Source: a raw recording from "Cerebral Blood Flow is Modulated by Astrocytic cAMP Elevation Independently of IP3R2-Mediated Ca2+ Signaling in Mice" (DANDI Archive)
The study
The authors ask whether a rise in astrocyte cAMP changes brain vessel diameter, and whether this needs calcium release through the IP3 receptor type 2. In the test mice, cortical astrocytes express bPAC, a bacterial enzyme that makes cAMP under blue light.

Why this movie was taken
It is one of many recordings and belongs to the control group compared with the bPAC mice. The mouse is a 10-week-old C57BL/6J male, awake. Somatosensory cortex is seen from above with a one-photon macroscope (560 nm excitation). A red astrocyte calcium indicator brightens as calcium rises; vessels are dark and single cells are not resolved. Left: fluorescence at fixed contrast. Right: smoothed change from the first 14 s (mid-grey none, white brighter, black dimmer; -20% to +20%). Blue light is on from 14.2 to 15.2 s; the even flash then is light leaking into the camera. The clip runs from 0 to 89.4 s in 150 frames, each an average of 3 raw frames (0.6 s), and is an excerpt of a longer recording. Motion and bleaching are not corrected; blood volume, movement and bleaching also change brightness. Scale not recorded; the view may be rotated or mirrored.

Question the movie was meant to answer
In a mouse of the control group, does the astrocyte calcium signal or the look of the vessels change around a blue-light pulse, and if so when and where?

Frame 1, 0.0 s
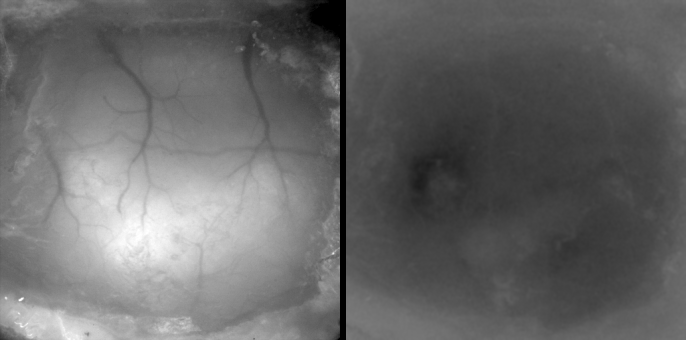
Astrocytes tile this awake mouse's somatosensory cortex and wrap its vessels with their endfeet. In other work, their calcium rises spontaneously or when noradrenaline signals arousal, largely through IP3 receptor type 2 release from the endoplasmic reticulum. Smooth muscle on arteries and arterioles sets vessel diameter and so local blood supply. The experiment asks whether astrocyte cAMP, raised by light-activated bPAC, acts on that muscle, and whether it needs this calcium. This control animal should show what the pulse and the animal's own fluctuations do without that comparison's bPAC effect.

The pulse is still 14 s away. Surface vessels branch across the cortex as dark trees because haemoglobin absorbs the excitation light; arteries and veins cannot be told apart with certainty here. The cortex is not at its baseline average: indicator signal is below the mean of the first 14 s almost everywhere, by roughly 10%, and lowest in a small area beside the branching vessel at one side of the window. Astrocytes are therefore probably in a low-calcium state before a spontaneous rise, although greater blood volume could also dim them. Bleaching alone would make the start brighter, not dimmer. The milder dimming beyond the cortex suggests that part of the offset is not astrocytic.

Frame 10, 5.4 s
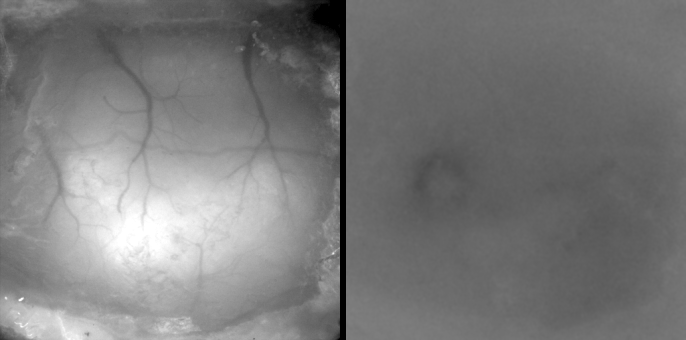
Astrocyte calcium is probably starting to rise across the whole cortex on its own, about nine seconds before any blue light. The indicator signal stays low and flat until about 2.4 s, then climbs through 3.6 and 4.8 s, cutting the deficit from roughly 10% to about 4-5%. Because the rise is nearly simultaneous, with no front crossing the tissue, it fits a shared drive better than a wave passed between neighbouring astrocytes. In other work, noradrenaline released at arousal or movement does this through alpha-1 receptors and IP3, with a delay of seconds; behaviour is not shown here.

The small ring-shaped patch beside the branching vessel recovers too but stays lowest, so astrocytes or blood content there differ locally. Surface vessels keep their course and apparent width. A fall in blood volume could also brighten the cortex, and the slight brightening beyond its edge suggests some of the change is scattered light or not astrocytic. Bleaching would do the opposite.

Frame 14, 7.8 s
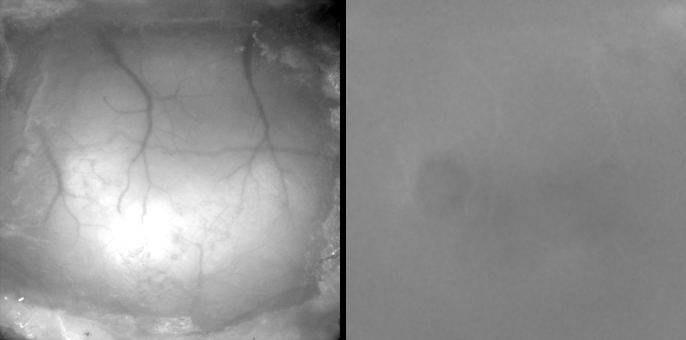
Astrocyte calcium is probably taking a second step up, still more than six seconds before any blue light, so this animal's cortex fluctuates without the pulse. The indicator signal stalls about 4-5% below baseline from 5.4 to 6.6 s, then climbs across the window to around baseline by 7.8 s, about 2% above it in the half where the largest vessels enter. That staggered timing suggests repeated bouts of a shared drive, perhaps arousal, rather than one smooth rise. Tissue beyond the cortex brightens too, so scattered light or blood volume may contribute.

The small patch beside the branching vessel changes from a ring to a faint disc that still lags its surroundings, as does a band of cortex next to it. By 7.8 s the two largest vessels show as thin, slightly brighter lines in the change map. The lines are centred on the vessels and the tissue has barely shifted, so sideways movement does not explain them. Endfoot calcium or less absorbing haemoglobin in the vessels could; their visible width does not clearly change, so constriction is not established.

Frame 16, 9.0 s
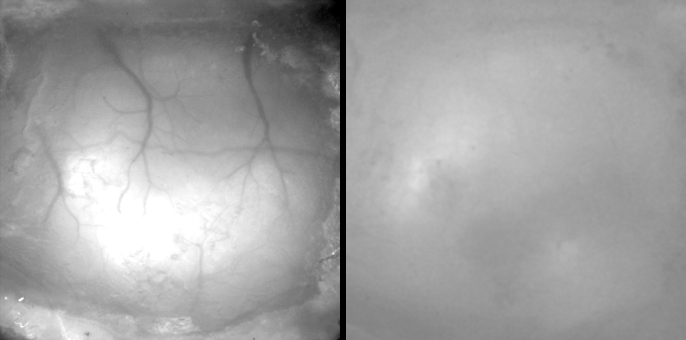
Astrocyte calcium probably surges across most of the cortex now, the fastest climb so far and still five seconds before any blue light. The indicator signal goes from about baseline at 7.8 s to several percent above it by 9.0 s, strongest (roughly 10%) in an arc of cortex along the branching side vessel. A weaker focus appears in the opposite half, while the band between them lags. All regions rise together but by different amounts, which fits a shared drive, perhaps arousal noradrenaline, acting on astrocytes that respond unequally.

The small patch beside that vessel breaks up: its outer edge becomes the brightest spot while its interior lags, so it was not a fixed low-calcium zone. The faint bright lines along the large vessels fade by 8.4 s, arguing against sustained constriction, and vessel widths look unchanged. The window's margins also brighten, by less, so scattered light, blood volume or movement may still contribute.

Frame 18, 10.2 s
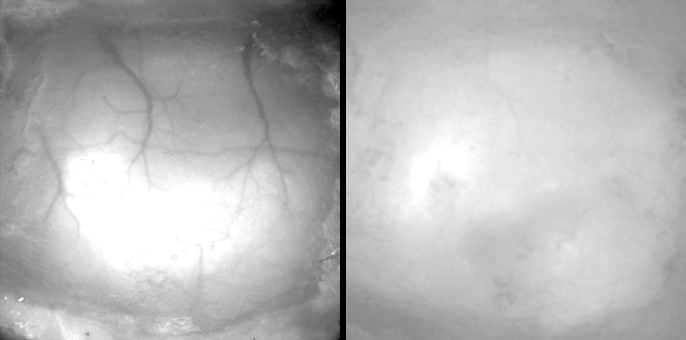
Astrocyte calcium is probably still surging across the whole cortex, four seconds before any blue light, so the pulse cannot be its cause. Most of the window climbs from about 7% above baseline at 9.0 s to roughly 14% at 10.2 s, and the arc along the branching side vessel reaches the +20% limit of the map. Cortex where the two large vessels enter leads, and the opposite half follows within about a second. That short, graded delay fits a shared drive, perhaps arousal noradrenaline, acting on unequally responsive astrocytes, better than a slow wave handed from cell to cell.

The band between the two foci rises too but lags near 11%. Part of it is the brightest cortex at rest, so the same absolute gain may give a smaller percentage there. Fine vessel segments near both foci rise less than the tissue. Steady absorption by blood cancels in a percentage change, so this needs added blood, such as slight dilation, or a background signal over the vessel that does not follow calcium. Large vessels keep their apparent width. Small vessels vanish only where the fluorescence display saturates, which is not evidence of constriction.

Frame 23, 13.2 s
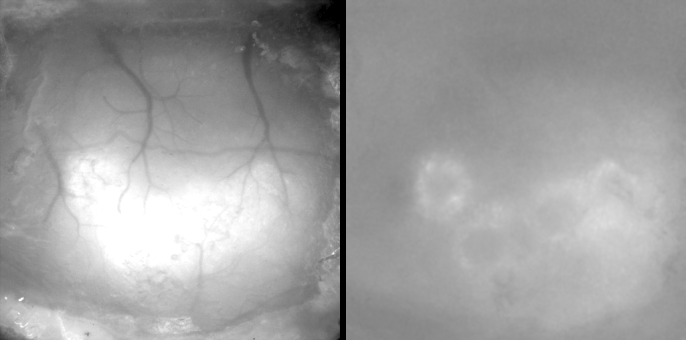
Astrocyte calcium probably peaks and then falls as release from stores wanes and pumps clear the cytosol. The turn is staggered: about 10.2 s around the two large vessels, 10.8 s over most of the cortex and 11.4 s in the opposite half. This whole cycle runs before any blue light. Cortex around the large vessels drops from roughly 16% above baseline to 3%, which is still above its level at 0 s. Growing blood volume, which often follows arousal, could add to the dimming; bleaching alone is unlikely to act this fast.

Recovery is uneven: cortex around the two large vessels falls most, while the opposite half, which peaked last, is still near 12% and a ring beside the branching side vessel near 8-9%. That ring closes around a slightly weaker centre, and similar, fainter discs appear elsewhere. They may mark dense indicator expression, where extra calcium buffering, high resting signal or sensor saturation lowers the percentage change. Fine vessels reappear there as the display desaturates, and large vessels keep their apparent width, so no diameter change is established.

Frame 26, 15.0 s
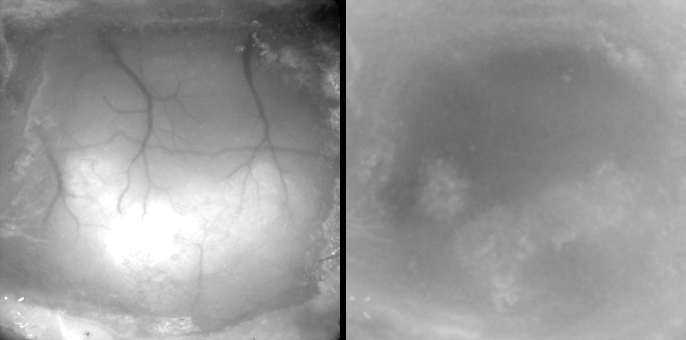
Astrocyte calcium is probably still falling as the blue pulse arrives, continuing the decline that began near 11 s. By 13.8 s the cortex around the two large vessels is already about 2% below baseline. At 15.0 s it is again about 2% below, although leaked light can only add signal, so the tissue itself has dimmed further. The brief lift at 14.4 s is therefore not evidence of calcium release: it is largest over the bright rim beyond the cortex, which scatters blue light but should hold few labelled astrocytes, and it is smaller at 15.0 s as the pulse ends.

The ring beside the branching side vessel has already filled into a disc by 13.8 s, before the light, as its rim falls to the level of its core. With the light on it looks mottled, and branched bright spots appear in the opposite half. Calcium could contribute, but uneven leak is as likely. Some red calcium indicators also brighten under blue light without calcium, an effect that decayed with half-lives of about a second or less in R-GECO1 [PMC3586699]. A response to the pulse can be judged only after the light ends. The large vessels keep their apparent width.

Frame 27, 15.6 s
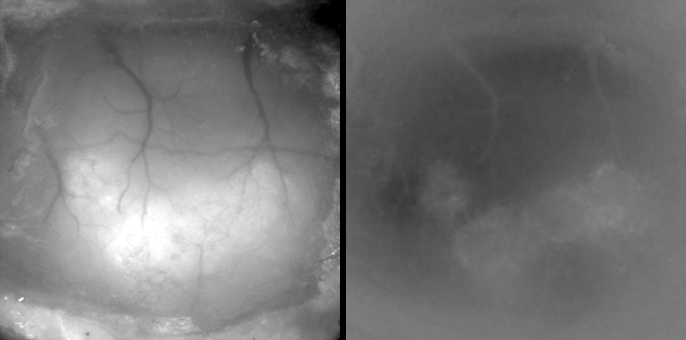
Astrocyte calcium is probably still sinking through its pre-pulse decline, with no clear sign that the blue light released more. With the light now off, the indicator signal drops within one frame. Most of that step is lost leak, since tissue beyond the cortex drops too. From 13.8 s, before the light, to 15.6 s the cortex has fallen no faster than it was already falling. It is now about 9% under baseline around the two large vessels, 6-7% in the disc beside the branching side vessel and 2-3% in the patchy opposite half, the order already present before the pulse. The branched bright spots largely fade with the light, so they were probably leak or a direct light effect on the indicator rather than lasting calcium.

The large vessels now stand out as lighter lines, which were almost absent at 13.8 s. Their absorption relative to the tissue has dropped by roughly a tenth, while measured width is unchanged. Less haemoglobin in the vessels, a small unresolved narrowing, or tissue dimming around them could do this. In other work blue light alone can dilate arterioles in mice without light-sensitive proteins [PMC5290324]; dilation should darken these vessels, so it is not supported. One trial cannot show whether the light caused the lines.

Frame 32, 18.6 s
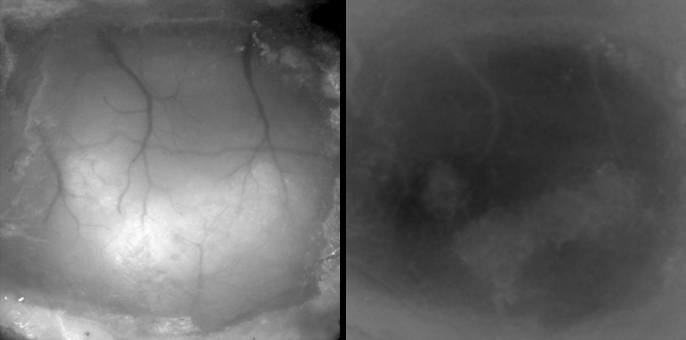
Astrocyte calcium is probably still draining across the whole cortex, with no net rise in the three seconds after the blue light. The indicator signal pauses at 15.6-16.2 s, then falls through 18.6 s, from about 9% to 12-13% below baseline around the large vessels and lowest beside the disc near the branching side vessel. The disc falls from 6-7% to about 12-13% below, and the patchy opposite half from 2% to nearly 9%, keeping its lag. This fits slower recovery in the opposite half, though a later start there also counts.

Much of the cortex is now as dim as at 0 s or dimmer, so calcium returning to rest may not explain everything. Growing blood volume, common after arousal in other work, probably adds absorption, and dimming beyond the cortex points to a shared non-astrocytic part. The pause coincides with the clearest vessel lines, so a small arousal to the light, hidden in the decline, cannot be excluded; the fall itself began earlier. The lines weaken by 17.4 s and recover by 18.6 s without measurable width change, so sustained constriction is not established.

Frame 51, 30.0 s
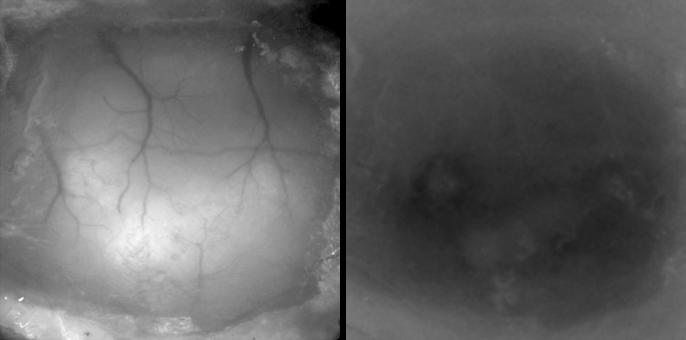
Astrocyte calcium probably reaches a low, resting-like state across the cortex, with no delayed rise that can be tied to the blue light. The last slow regions catch up: the patchy opposite half sinks from about 9% to nearly 15% below baseline by 24 s, leaving two small lighter islands, while the disc beside the branching side vessel shrinks to a core inside a darker ring. That neighbourhood is again among the lowest, as at 0 s.

Cortex around the large vessels first makes a weak bump, regaining 2-3 points by 21.6-22.8 s. Signal then bottoms near 25-26 s, around 15% below baseline and lower than at the start, and regains several percent by 28.8 s, most around the large vessels, before slipping slightly. Tissue beyond the cortex dips and recovers too, so blood volume probably contributes; bleaching cannot explain the recovery.

The lighter lines along the large vessels strengthen at 20.4-21.6 and 28.2 s, with each partial recovery, and are faint at 30.0 s. They are centred on the vessels and the tissue has not shifted, so movement is unlikely. Changing haemoglobin in the vessels is more plausible; visible width is unchanged, so constriction is unproven.

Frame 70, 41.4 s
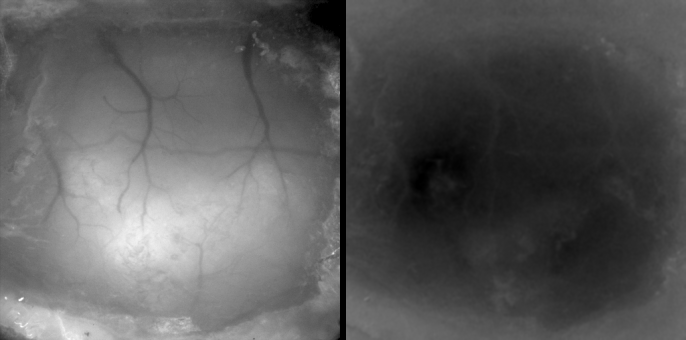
Cortical astrocytes probably stay near rest while blood volume or residual calcium drifts, and still nothing resembles a release of calcium by the blue light. The partial recovery ends at about 33.0 s, with much of the cortex near 9% below baseline. By 36.0 s the signal is falling again, and it reaches roughly 15% below by 39.6-41.4 s. The ring beside the branching side vessel falls furthest, nearly to the map's -20% limit, while its core stays slightly lighter. Baseline includes the early surge, so these values overstate any fall below true rest.

Tissue beyond the cortex dims much less, so this fall is mainly cortical: more absorbing blood, lower astrocyte calcium, or both, with bleaching perhaps adding a slow part. Starting some 20 s after the pulse, it has no clear link to it.

Faint lighter lines persist along a large vessel and its cross-branch from 36.0 s. A steady faint line during a low suits vessels dimming less than tissue, because part of the signal over a vessel may not follow calcium. Visible width is unchanged, so constriction is not established.

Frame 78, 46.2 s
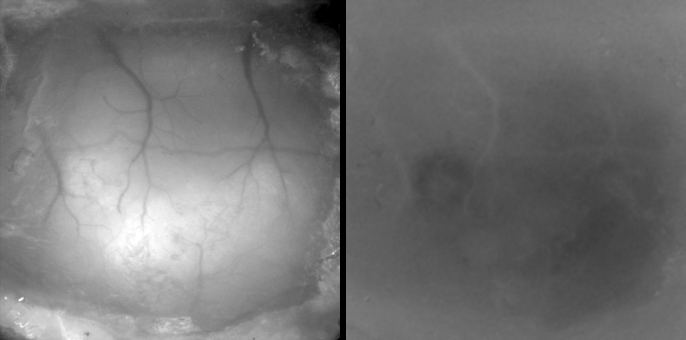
Astrocyte calcium is probably rising again across the cortex on its own, about 30 s after the blue pulse. The indicator signal stays near 14-15% below baseline until 44.4 s, then climbs abruptly through 45.6 and 46.2 s. It reaches about 4-5% below around the first large vessel, but only 9-10% below in the opposite half. This speed and the lack of a slow crossing front resemble the pre-pulse surge, so a recurring shared drive such as arousal is likelier than a delayed light response.

The dark ring beside the branching side vessel regains roughly 10 points and fades towards its surroundings, as expected of tissue that swings widely in both directions. Tissue beyond the cortex brightens less but in step, so falling blood volume may contribute.

The large vessel and the side vessel stand out as lighter lines, strongest at 45.6 s while the tissue is still climbing. Endfoot calcium or less haemoglobin in the vessels could explain this. In other work, total haemoglobin in large draining veins drops early at locomotion onset, before blood volume grows in the cortex [PMC11931294]. Whether these vessels are veins and whether the mouse moved are unknown, and without a visible width change constriction remains unproven.

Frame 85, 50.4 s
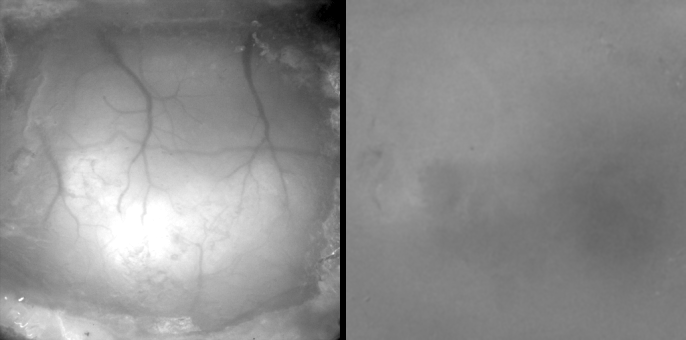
Astrocyte calcium is probably surging again across the cortex, some 35 s after the blue pulse, with the stepwise start and regional order of the spontaneous pre-pulse event. The rise reported at 46.2 s was only a brief step: the indicator signal slips back several points by 48.0 s. It then climbs quickly from 49.2 to 50.4 s, reaching a few percent above baseline around the first large vessel and beside the branching side vessel. The opposite half rises too, but lags near 4% below. This repeat favours a recurring shared drive, perhaps arousal noradrenaline, acting on the same unequally responsive astrocytes, over a delayed light effect.

The dark ring beside the side vessel fills into a faint lagging disc, as at 7.8 s. Tissue beyond the cortex brightens less, so falling blood volume or movement may contribute.

The lighter vessel lines fade by 48.0 s, return weakly, then nearly merge with the brightening tissue. Vessel width does not visibly change, so sustained constriction is unsupported.

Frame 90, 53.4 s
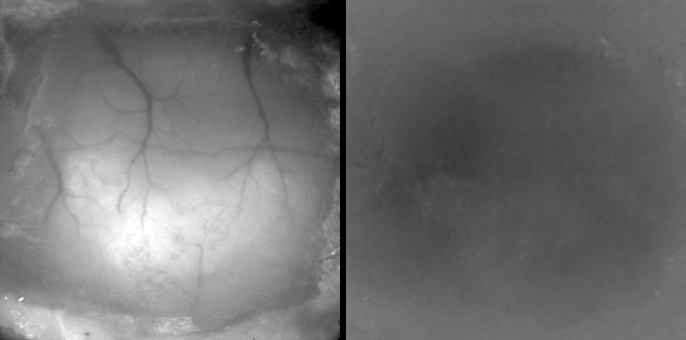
Astrocyte calcium probably peaks at about 51.0 s and then falls across the cortex, about as steeply as after the first surge. Cortex around the first large vessel and beside the branching side vessel reaches 6-8% above baseline, but the opposite half only regains baseline, so the cortical mean is about 4%. Measured from the low just before it, near 15% below baseline, the whole rise is still about three quarters of the first one: a lower starting point, more than a weak response, keeps this peak down. Signal is near baseline by 52.2 s and 7-10% below by 53.4 s. Tissue around the first large vessel falls furthest, as in the first cycle. Arousal also dilates arteries in other work, so added haemoglobin absorption is plausible. The margins dim less.

The disc beside the branching side vessel gains a brighter rim at the peak, then becomes a mottled patch barely lighter than its surroundings. Core and rim turn together, so the core swings less rather than more slowly.

Thin dark lines appear along the large vessels at 52.2 s and mostly fade by 53.4 s. More haemoglobin in the vessels, as with slight dilation, could explain them, but width does not measurably change. The repeated cycle still looks spontaneous rather than driven by the pulse.

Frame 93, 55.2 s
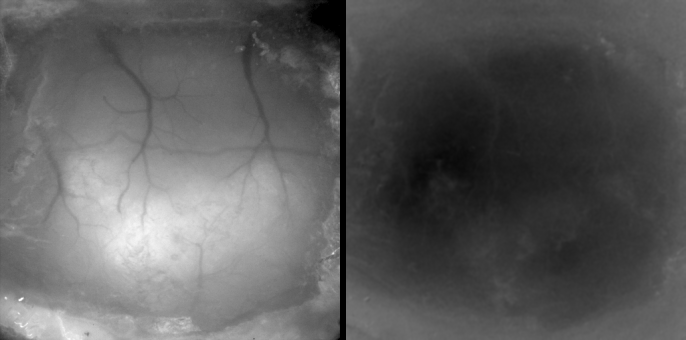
Astrocyte calcium probably keeps falling towards its pre-surge level, and growing blood volume may deepen the loss of signal. Cortex around the first large vessel drops from roughly 9% below baseline to about 15%, fastest until 54.6 s and then more slowly. Only about four seconds after the peak, much of the window is back near its 44.4 s level. The first surge fell at a broadly similar rate, so speed alone does not show that blood is responsible. The margins dim much less, so the change is mainly cortical.

The darkest tissue now borders the disc beside the branching side vessel, while the disc's mottled core stays one to two points lighter. The patchy opposite half, which turned over slightly later, is also still a few points higher, repeating the earlier order of recovery. Faint lighter lines return along the first large vessel as the surrounding tissue darkens; without measurable narrowing, constriction is not established. Nothing here is tied to the light 40 s earlier.

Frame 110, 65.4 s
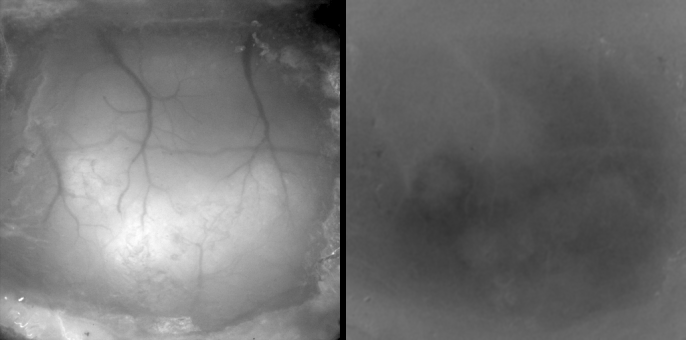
Astrocyte calcium probably makes one brief rise that fails and then climbs again, about 45-50 s after the pulse. The fall bottoms near 56.4 s, at roughly 16% below baseline around the first large vessel, with the ring beside the branching side vessel nearing the map's limit. The cortex then brightens to about 7% below by 60.0 s, slips back to 12-13% by 61.8-63.0 s, and reaches around 5% below by 65.4 s. Tissue around the first large vessel rises most and the opposite half less, though in step, and the ring lightens around its paler core. These repeated short rises suggest brief bouts of a shared drive, perhaps arousal, though a fall in blood volume could produce the same brightening.

The first large vessel and the side vessel stand out as lighter lines at 58.8-59.4 s, fade by 61.8 s, and strengthen again at 64.2 s. Each time the lines are strongest about a second before the tissue peaks. That order suggests an early vascular part of the same drive, such as less haemoglobin in the vessels, before the tissue signal is highest; endfoot calcium is another possibility. Measured width is unchanged, so constriction remains unproven.

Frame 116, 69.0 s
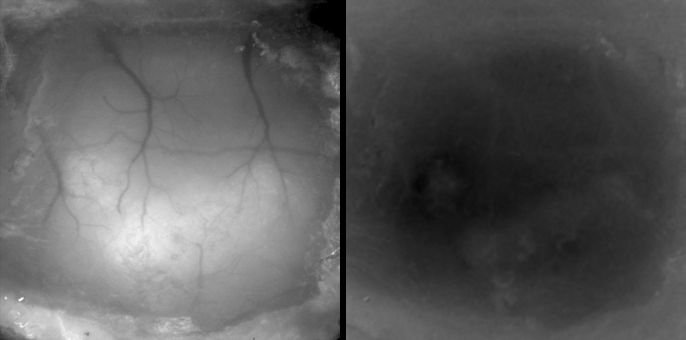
Astrocyte calcium probably falls back before the rise can become a full surge. The indicator signal holds near 5-6% below baseline around the first large vessel until 66.0 s. It then drops to about 14% below by 69.0 s, with a short pause at 67.2-67.8 s, returning roughly to its level before the bump. A shared drive too brief or weak to sustain store release would fit. Growing blood volume could produce the same fall, and the margins also dim, though less.

Cortex around that vessel again falls most, while the opposite half changes less. The ring beside the branching side vessel darkens towards the map's limit around a paler, mottled core, repeating the local contrast of earlier lows.

The lighter vessel lines fade by 66.6 s, return faintly at 67.8 s, within the pause in the fall, and weaken again by 69.0 s as the tissue dims. So they again accompany even a small upward push on the tissue signal rather than its level, which suits a change in the vessels tied to the same drive. Visible width is unchanged.

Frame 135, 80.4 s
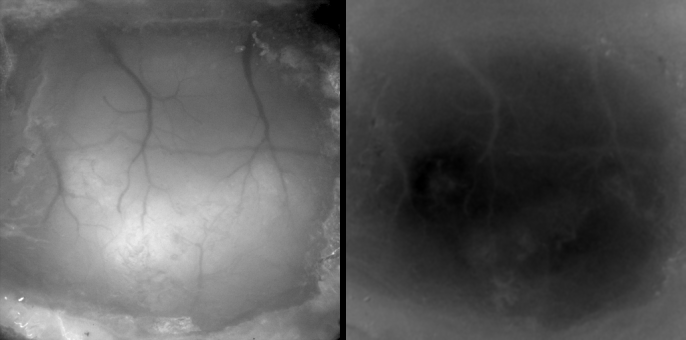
Astrocyte calcium probably makes another brief, failed rise, sinks to the lowest signal so far, then perhaps begins to recover, all nearly a minute or more after the pulse. Cortex around the first large vessel brightens to about 8% below baseline by 72.0 s, then falls to roughly 17% below by 78.0-78.6 s, with the tissue around the disc's pale core reaching the map's limit. By 80.4 s that vessel's surroundings regain about three points while the opposite half stays low, the usual order. Margins shift less. More blood could deepen the low, and slow bleaching could make later lows slightly deeper.

The large and side vessels become lighter lines at 70.8-71.4 s, as the bump climbs, and more strongly at 80.4 s, as the next recovery starts, each time before the tissue has peaked. The lines stay centred on the vessels without tissue shift, so movement is unlikely. Less haemoglobin in the vessels, or endfoot calcium, remains possible. Without measurable narrowing, constriction is still unproven.

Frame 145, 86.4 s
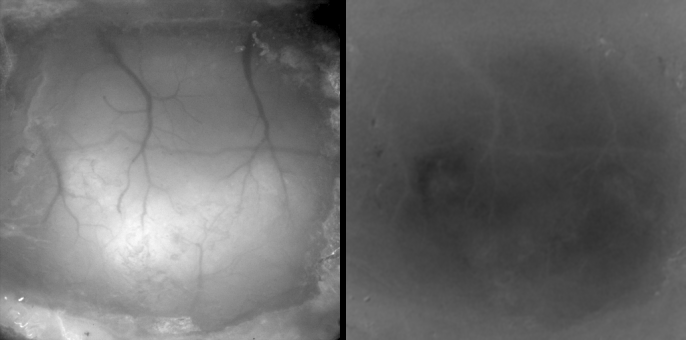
Astrocyte calcium probably makes another short, failed rise and then starts a second, about 70 s after the pulse, so the cortex is still cycling on its own. Tissue around the first large vessel brightens from roughly 13% below baseline to about 8% below by 81.6 s, holds briefly, slips back to around 13% by 84.6 s, and regains about 8% below by 86.4 s. The opposite half follows but stays lower. This fits repeated weak bouts of a shared drive, though brief falls in blood volume could produce the same pattern, and the margins brighten in step.

The ring beside the branching side vessel fades, darkens and partly fades again around its paler core, tracking each swing.

The large vessels show as lighter lines at 80.4-81.0 s, nearly vanish as the tissue dims, and return at 85.2-85.8 s, again before the tissue is brightest. That repeated lead of about a second supports a vascular change at the start of each bout, through less haemoglobin in the vessels, or endfoot calcium. Measured width is unchanged, so constriction remains unproven.

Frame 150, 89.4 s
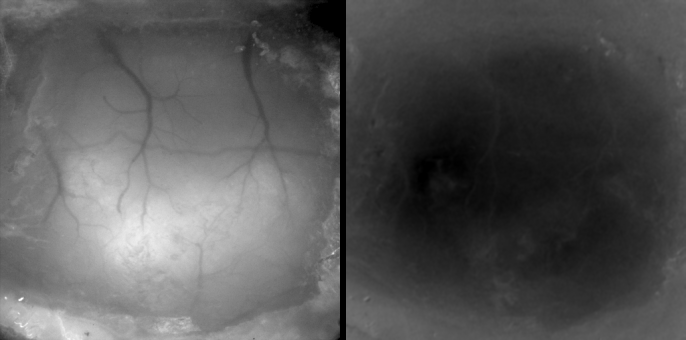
Astrocyte calcium probably drops back once more, so the second rise of this pair also fails to become a surge. The indicator signal holds until 87.0 s, with the opposite half still 2-3 points lower. It then falls steadily, fastest around the first large vessel, from about 8% to 15% below baseline, which brings it level with the opposite half by 88.8 s. The ring beside the branching side vessel reaches the map's limit in places around its paler core. The signal is still falling and stays about two points above the deepest low near 78 s; the margins dim too, so more blood or another non-astrocytic change probably contributes.

The lighter lines weaken by 87.6 s, but a thin line stays along the first large vessel as the tissue darkens. A faint line in lows probably means that the vessel dims less than the tissue, while the stronger lines come early in rises.

Across the clip, this control cortex cycles on its own: its largest surge precedes the pulse, and no lasting calcium rise or vessel-width change can be tied to the light. Lighter vessel lines did appear just after it, as they also did at other times. Small diameter changes cannot be excluded.

